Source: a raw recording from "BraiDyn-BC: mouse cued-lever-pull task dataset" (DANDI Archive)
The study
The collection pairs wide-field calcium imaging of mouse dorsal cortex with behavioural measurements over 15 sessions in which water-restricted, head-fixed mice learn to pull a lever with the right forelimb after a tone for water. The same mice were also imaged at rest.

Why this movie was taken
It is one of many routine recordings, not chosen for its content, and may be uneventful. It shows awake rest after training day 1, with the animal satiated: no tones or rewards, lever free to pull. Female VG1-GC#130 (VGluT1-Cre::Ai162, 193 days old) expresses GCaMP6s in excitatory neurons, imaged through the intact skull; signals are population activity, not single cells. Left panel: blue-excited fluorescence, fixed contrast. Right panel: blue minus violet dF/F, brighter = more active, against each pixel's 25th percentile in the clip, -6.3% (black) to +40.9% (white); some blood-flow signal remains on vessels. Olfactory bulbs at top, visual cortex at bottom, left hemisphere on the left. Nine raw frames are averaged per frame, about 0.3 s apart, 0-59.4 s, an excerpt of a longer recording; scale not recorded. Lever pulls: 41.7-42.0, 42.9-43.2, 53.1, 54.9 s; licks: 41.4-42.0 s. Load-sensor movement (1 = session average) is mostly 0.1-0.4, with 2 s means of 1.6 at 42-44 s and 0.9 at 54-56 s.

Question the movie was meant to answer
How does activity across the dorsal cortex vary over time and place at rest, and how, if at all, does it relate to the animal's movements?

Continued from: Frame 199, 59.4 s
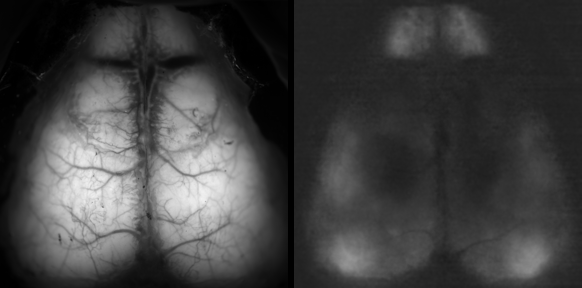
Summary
Excitatory neurons of the dorsal cortex, coupled by callosal and corticocortical fibres and shared thalamic and neuromodulatory inputs, formed changing, mostly bilateral patterns throughout this rest period. Early activity alternated between retrosplenial-visual and anterolateral areas. From 5.1 to 8.4 s frontal and lateral populations repeatedly rose and fell silent, culminating in a burst beyond 40.9% dF/F, followed by a deep trough at 9.9-10.5 s. Similar but smaller anterolateral bursts came at 25.2 s (20%) and 39.0 s (32%). At 17.1 and 33.0 s nearly the whole cortex activated within one or two 0.3 s steps and mostly collapsed within 0.3-0.6 s, probably through a shared drive and then recruited inhibition; a slower, visual-led event spread over most of the cortex at 36.9 s. Visual cortex often kept its own course, sometimes in one hemisphere only. During licking and lever pulls from 41.4 to 43.2 s, limb and body somatosensory areas rose over several steps, outlasted frontal activity and faded by 44.4 s. The movie ended with lateral visual and lateral somatosensory activity, joined by the olfactory bulbs. Residual blood flow may have shaped some troughs and the slow visual activity near 32 s, but not the sharp events, which were equally large before correction.

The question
The movie answers this partly. Variation over time and place is clear: activity was frontal-lateral at 8.4, 25.2 and 39.0 s, cortex-wide at 17.1 and 33.0 s, and posterior at 33.6, 36.9 and 59.4 s. The largest events had no logged pull or lick, so lever action was not required. The relation to movement depends on area. Across 2 s windows, load-sensor movement rises with activity in the paired medial somatosensory patches and retrosplenial cortex (rank correlations about 0.65), less with lateral frontal cortex (0.25) and not with lateral visual cortex (0.04). In the 26 quiet windows (load 0.4 or less) the two stronger links remain, at about 0.5. The patches rose at 41.4-42.6 s, before and during the first pull, and at 55.2-55.5 s, just after the fourth, both in periods of raised load. However, they also appeared at 46.2 and 50.7 s without a logged pull, and the 53.1 s pull came with frontal-lateral activity instead. Four pulls in one minute and no face or whisker record cannot separate internal drive from small movements.

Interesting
1. Sharp events switched on and off very fast, both anterolateral (6.6, 8.4, 25.2, 39.0 s) and cortex-wide (17.1, 33.0 s). They halved in roughly 0.2-0.35 s, fast but possible for GCaMP6s [PMC4177405], and appeared in uncorrected fluorescence, so correction error is unlikely; only the 8.4 and 39.0 s bursts came with a noticeable, still sub-pixel, tissue shift. They could be synchronized resting volleys, brief facial movements or interictal-like discharges, which in other GCaMP6 lines favour anterolateral cortex and usually spare visual cortex [PMC5604087]. Similarly brief events occur in clips from this mouse on two later days and from another mouse of the same age, but not in one clip from a 115-day-old mouse. The events are clear, but their cause is uncertain. Local field potential recording, unaveraged two-channel traces, face video and control mice without GCaMP would help.

2. Visual cortex was repeatedly active on one side, and the side changed: left at 12.3-12.9 and 29.7-32.7 s, right at 8.1, 16.5 and 33.6-36.0 s. Most other areas were nearly symmetric. Because both sides take turns, uneven optical access is unlikely; one-sided visual input or local circuit excitability fits better. I am fairly sure of the asymmetry, not its cause. Retinotopic mapping, eye tracking, darkness and comparison across sessions would test it.

3. The olfactory bulbs brightened as frontal cortex fell in the first 10 s (7.5, 8.7, 9.6 s), but over the whole minute they were almost unrelated to frontal cortex and instead followed the paired medial somatosensory patches within about 0.3 s (correlation about 0.5). Shared coupling to body movement, sniffing or arousal could explain this, but confidence is modest because blood flow may contribute. Respiration, whisker and pupil recordings, with vessel regions analysed separately, would test it.

